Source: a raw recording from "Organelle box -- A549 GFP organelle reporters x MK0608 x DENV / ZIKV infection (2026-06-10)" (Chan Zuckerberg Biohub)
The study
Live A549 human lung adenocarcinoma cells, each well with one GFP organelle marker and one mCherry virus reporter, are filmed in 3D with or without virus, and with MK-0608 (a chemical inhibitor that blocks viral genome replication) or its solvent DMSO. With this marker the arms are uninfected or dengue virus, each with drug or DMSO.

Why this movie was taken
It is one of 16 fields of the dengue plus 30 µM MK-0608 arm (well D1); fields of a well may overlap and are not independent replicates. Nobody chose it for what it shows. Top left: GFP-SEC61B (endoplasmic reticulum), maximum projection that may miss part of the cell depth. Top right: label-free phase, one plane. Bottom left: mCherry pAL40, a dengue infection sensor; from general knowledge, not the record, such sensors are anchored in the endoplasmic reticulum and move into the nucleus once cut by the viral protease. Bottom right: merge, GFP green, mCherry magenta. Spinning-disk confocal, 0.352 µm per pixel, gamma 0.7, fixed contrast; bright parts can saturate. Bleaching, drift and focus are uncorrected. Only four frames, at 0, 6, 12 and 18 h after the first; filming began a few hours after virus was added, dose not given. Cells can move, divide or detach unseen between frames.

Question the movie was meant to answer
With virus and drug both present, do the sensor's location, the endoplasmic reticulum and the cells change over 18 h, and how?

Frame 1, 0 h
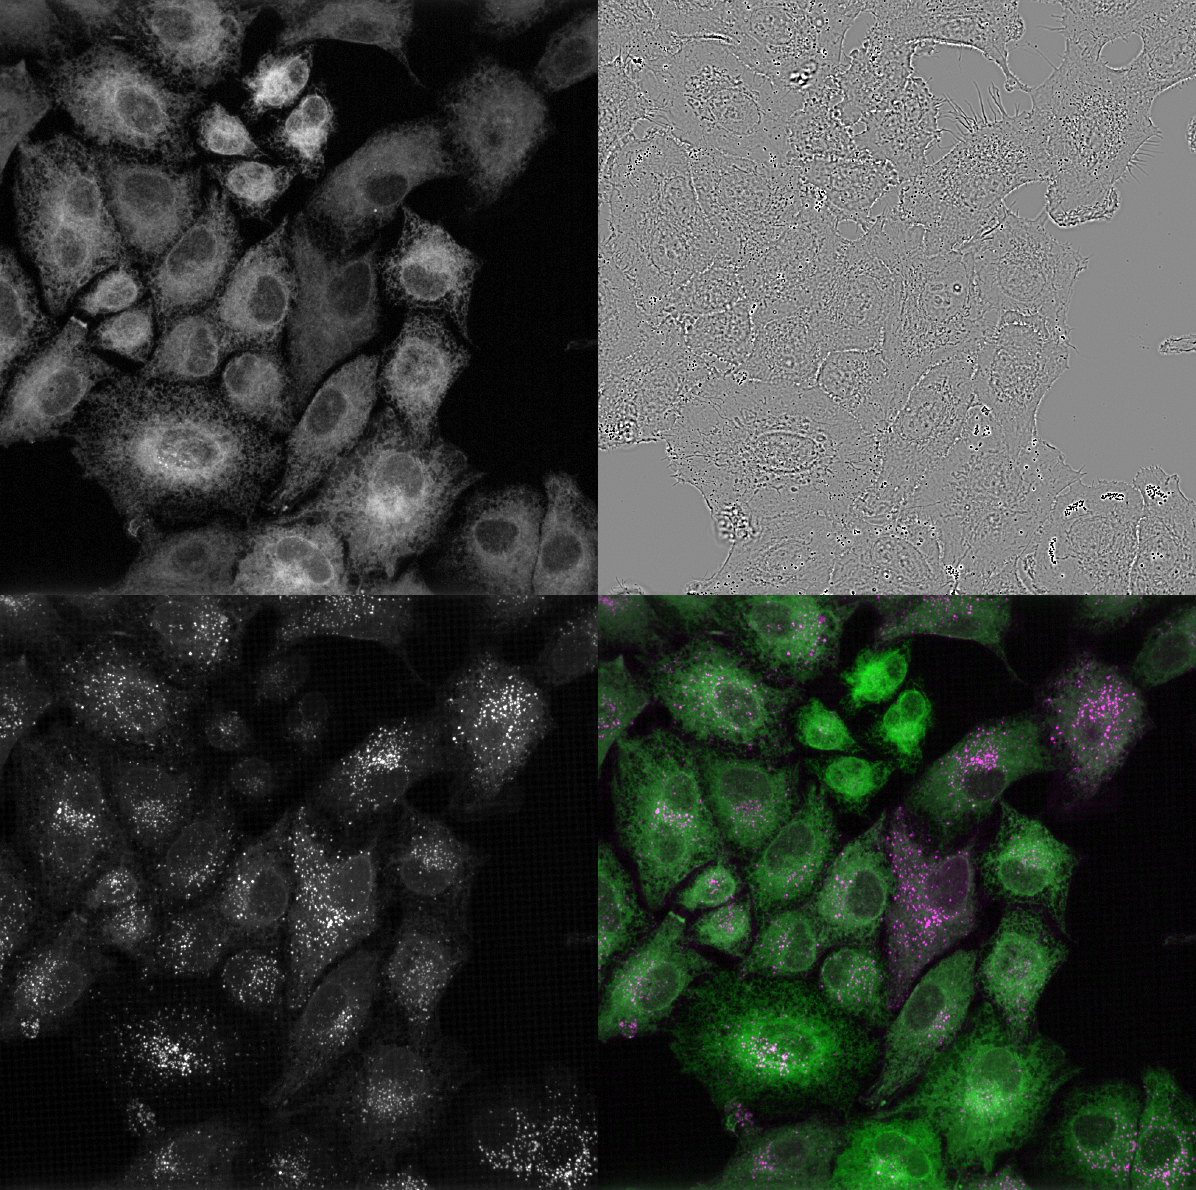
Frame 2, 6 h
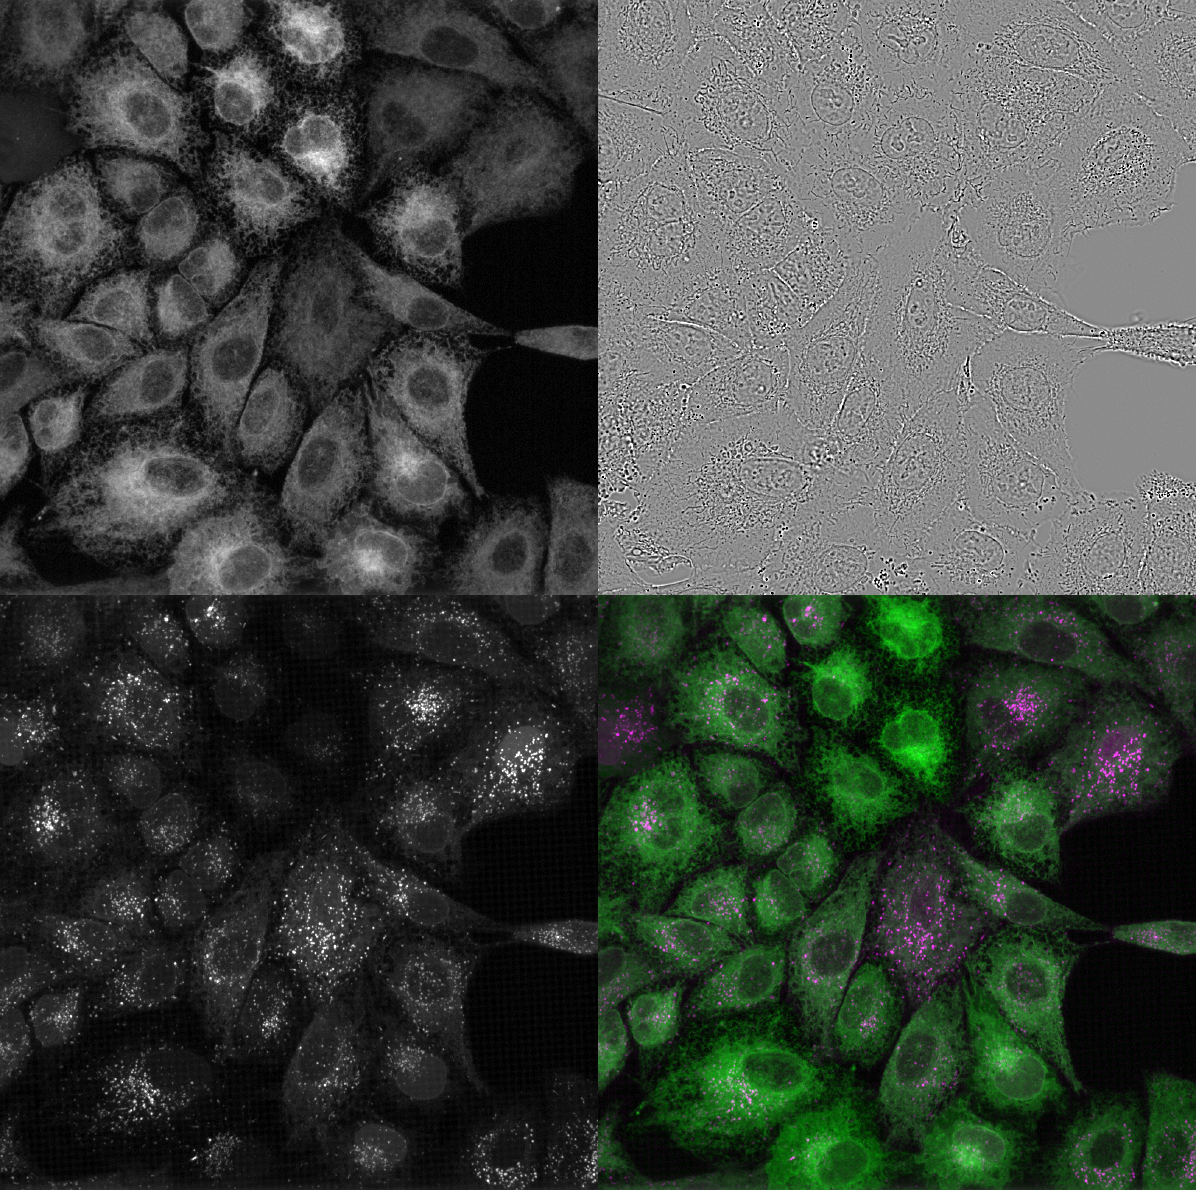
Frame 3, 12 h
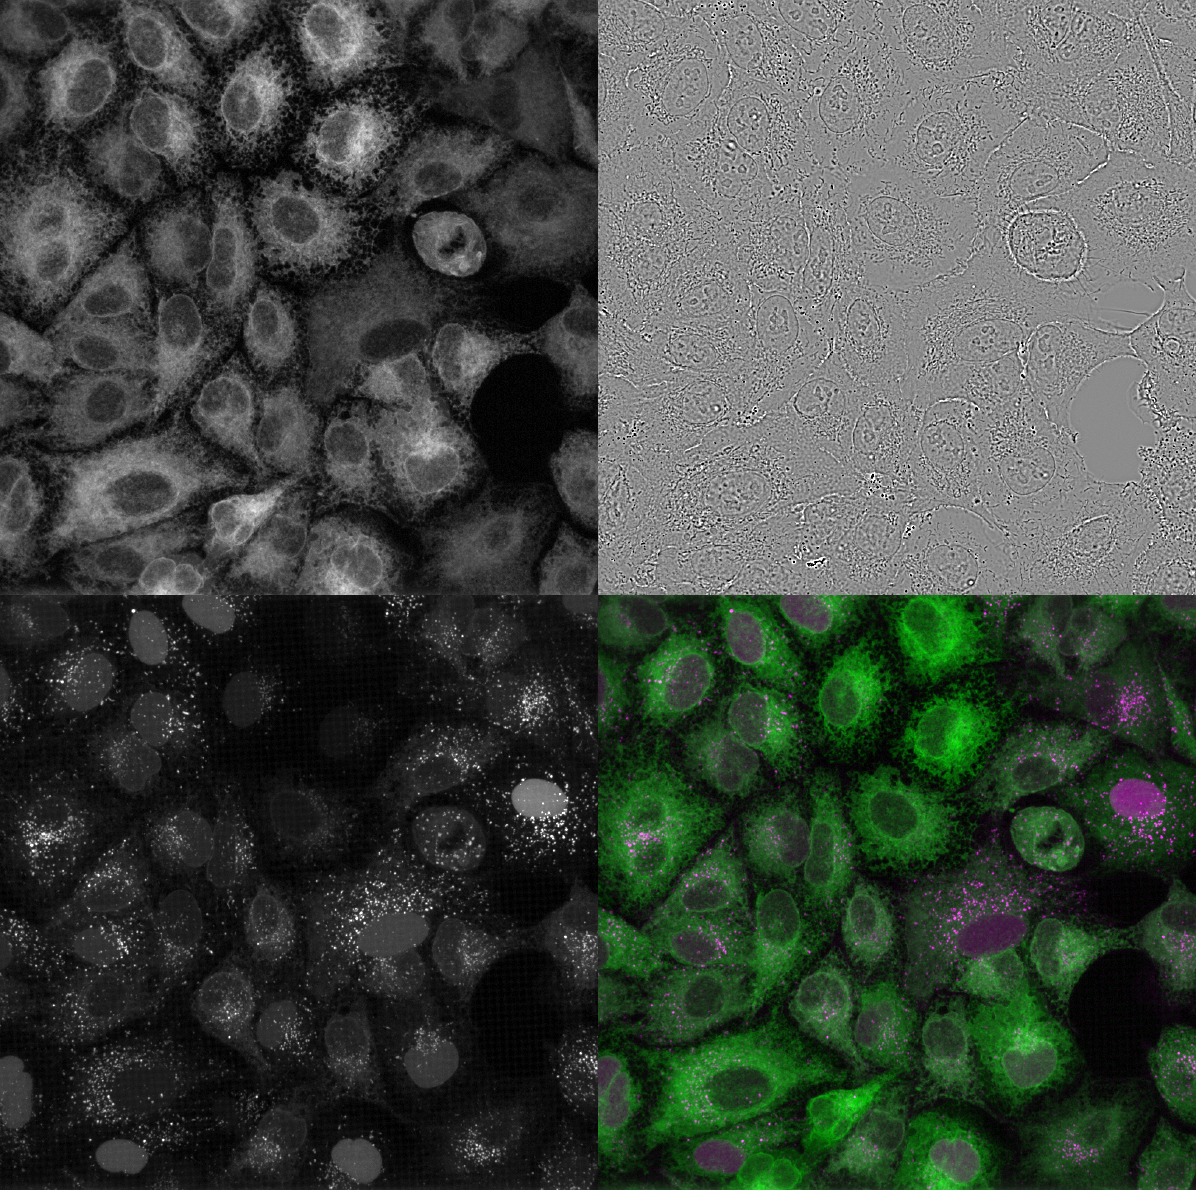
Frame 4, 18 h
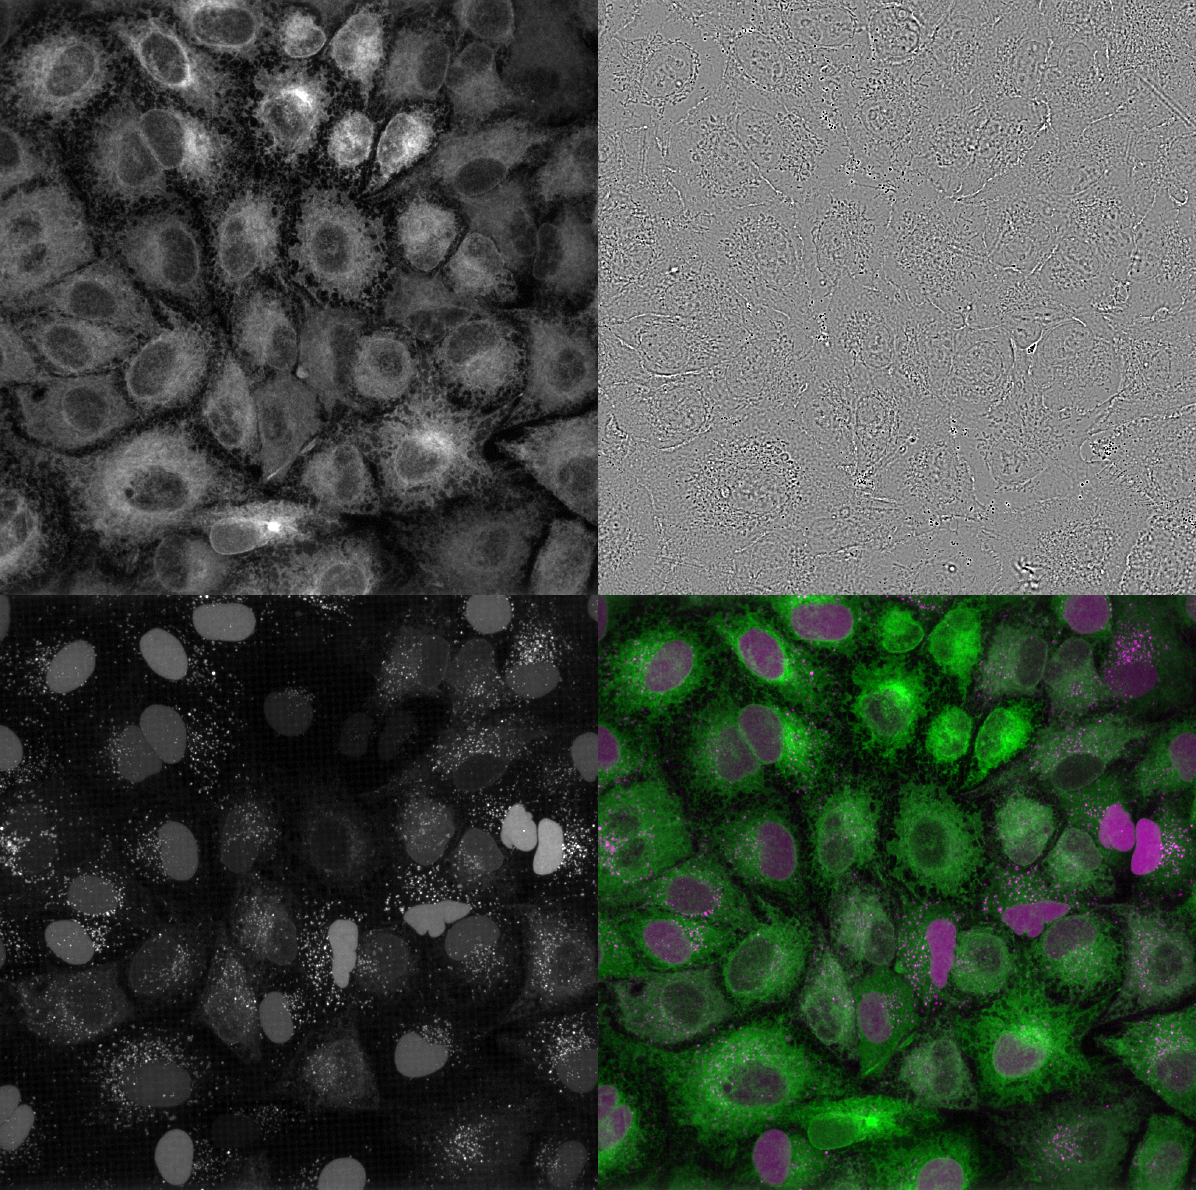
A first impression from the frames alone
Sensor moves into nuclei despite MK-0608, and the responding nuclei keep brightening while the ER stays lacy. Seen: nuclei are mostly dark at 0 h, there are a few candidates at 6 h, about ten clear discs at 12 h, and about half the cells have discs at 18 h. Earlier discs brighten as the smooth cytoplasmic haze fades. Knowledge: MK-0608 targets genome copying, so incoming genomes can still be translated into protease. Inference: the sensor may be integrating a small, slow protease dose, or the drug may be leaky. By the earlier notes, DMSO cells go on to dense juxtanuclear ER while these do not, so protease activity and ER remodelling may need different amounts of viral replication. A simple 12 h delay of both is the main rival.

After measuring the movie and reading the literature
Dengue sensor switches on late despite drug
In two fields of one dengue-infected well given the replication blocker MK-0608, the infection sensor still moved into many nuclei, roughly 6 to 9 hours later than without drug, while the endoplasmic reticulum mostly lacked the dense clumps of undrugged cells; whether that is a true separation or only a delay is undecided.

The dengue sensor sits on the ER until the viral protease cuts it, then its red part enters the nucleus (general knowledge; same principle in PMC9640912). Does this happen when genome copying is blocked by MK-0608, and does the ER follow?

It happens. In the main movie no nucleus passes a uniform-disc test at 0 or 6 h, 13 do at 12 h and 25 at 18 h, about half the cells. A second field of the same well gives 0, 1, 20 and 41. Two uninfected fields, one drugged and one not, give only a few ragged false hits. All 22 discs that could be linked from 12 to 18 h brightened; 11 could not be linked.

The drug delays. With DMSO, discs number 36 and 15 at 6 h and dominate by 12 h. Once discs appear, their rise per 6 h is similar with and without drug (x1.5-1.8 against x1.8-2.1). The lag is about 6-9 h, limited by 6 h sampling and less than the 12 h first proposed. Silence followed by take-off fits leaky, delayed replication better than translation of incoming genomes, and published EC50 values of 5-15 µM make leakage at 30 µM plausible. Cause is inferred: no viral RNA or protein was measured.

The ER mostly stays lacy. Dense SEC61B masses fill 4-7% of cell area with DMSO at 12-18 h, but 1.1% and 0.6% with drug at 18 h; a few drugged, disc-positive cells do show bright ER.

Is this separation or delay? At equal nucleus-to-surround ratio, 2 of 38 drug cells have packed ER against about 65 of 105 DMSO cells. But most of those DMSO cells are late, and within the DMSO well the ER itself trails the sensor. Against 6 h DMSO cells only, the gap rests on 9 and 5 cells, disappears with a second measure, and is absent in C1_11 at equal nuclear level. Three very strong drug cells were packed by the first metric. Matching by time since switching was not done. So delay plus ER lag is the leading reading, and different thresholds remain possible.

Nothing here shows that ER packing needs RNA copying: viral proteins made without replication remodel ER. No paper accompanies the data. Sensor-ER correlation is published (PMC9640912); what is left is the same readout under a polymerase inhibitor, in one well.

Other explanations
Within incomplete inhibition: (a) delay plus the usual ER lag, about 45%; (b) delay plus too little viral protein for ER packing, i.e. some real separation, about 25%. For (a): D1 18 h resembles C1 6 h in ER; C1_11 6 h cells at equal nuclear level are no more packed; peak ER p98 is not different between C1 6 h and D1 18 h (0.300 v 0.271, p=0.32). For (b): D1 18 h discs are further on than C1 6 h (nuclear 0.169 v 0.121; nucleus:surround 7.0 v 4.3) without more ER packing; 2 of 38 against about 65 of 105 at matched ratio.
Translation of incoming genomes only, replication fully blocked (about 12%): the drug spares translation, but there are no clear discs at 0 h and 1 at 6 h across two fields, then steep rises. Not excluded.
Direct drug effect on ER remodelling (about 8%): uninfected drugged ER is lacy, induced remodelling untested.
Unequal dose, density or drug timing between wells C1 and D1 (about 8%): not excludable with one well per arm.
Bleed-through, bleaching, focus or display scaling (about 2%): discs are uniform, GFP-dark, and absent in uninfected fields at the same contrast.

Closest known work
Nearest, PMC9640912 (opened): FlavER, an ER-anchored dengue protease sensor with an ER marker, live in U2OS; nuclear entry from about 8 h, half-maximum about 14 h, nuclear sensor correlates with perinuclear ER signal. Left as new: the same readout with a polymerase inhibitor, in A549; no inhibitor appeared in the passages read.
PMC4862633 (opened): 7DMA (MK-0608) delays Zika disease; quotes EC50 of 5-15 µM for flaviviruses including dengue; activity kept when added up to about 10 h after infection. No sensor or ER imaging.
PMC6508626 (opened): replication-independent expression of the dengue polyprotein forms vesicle packets in about 25% of cells, so ER remodelling needs viral proteins and not RNA copying itself. Plasmid, electron microscopy.
PMC10754076 (opened): flavivirus ER clusters converge into perinuclear compartments; Zika NS1-5 or NS1-4B alone do it. Probably what the dense DMSO ER is (inference).
PMC10076608 (opened): confirms that 7DMA is MK-608, a polymerase inhibitor used on dengue.
PMC6714791 (abstract only): tick-borne encephalitis virus replication compartments without RNA replication. PMC5697845 (abstract only): another dengue protease translocation sensor.

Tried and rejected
Not run: matching ER by time since each cell's switch, the decisive in-data test; the 6 h gaps, cell movement and few linked cells would make it weak.
First detector, local contrast alone, took puncta clouds (12-34 per uninfected frame); rejected. First ER ring, not cell-masked, was inflated beside empty background, so its C1 6 h v D1 18 h difference (2.67 v 2.22, p=0.02) is weak; replaced by a cell-masked 6 µm ring (statistics completed in a check after a script error).
Results against separation: in a check the three D1 cells with ratio >16 had ER 3.3, two of three above 3; second ER measure not significant against C1 6 h; C1_11 6 h no more packed at equal nuclear level; peak ER equal (p=0.32); C1_15 is more packed even at low ratio (2.1-2.2, 9 cells), so wells or fields differ at baseline. At ratio 1.5-5 the arms match (1.79 v 1.70, p=0.5). Disc solidity shows no clear arm difference.
Projection: GFP is a maximum projection that may miss depth, so a taller or rounder cell looks denser; treated alike in all arms, it cannot easily make 52-56 against 9-11 blobs, but could blur small differences. The record does not state the mCherry projection. Clipping would understate the brightest DMSO ER. Six-hour sampling limits the delay estimate.

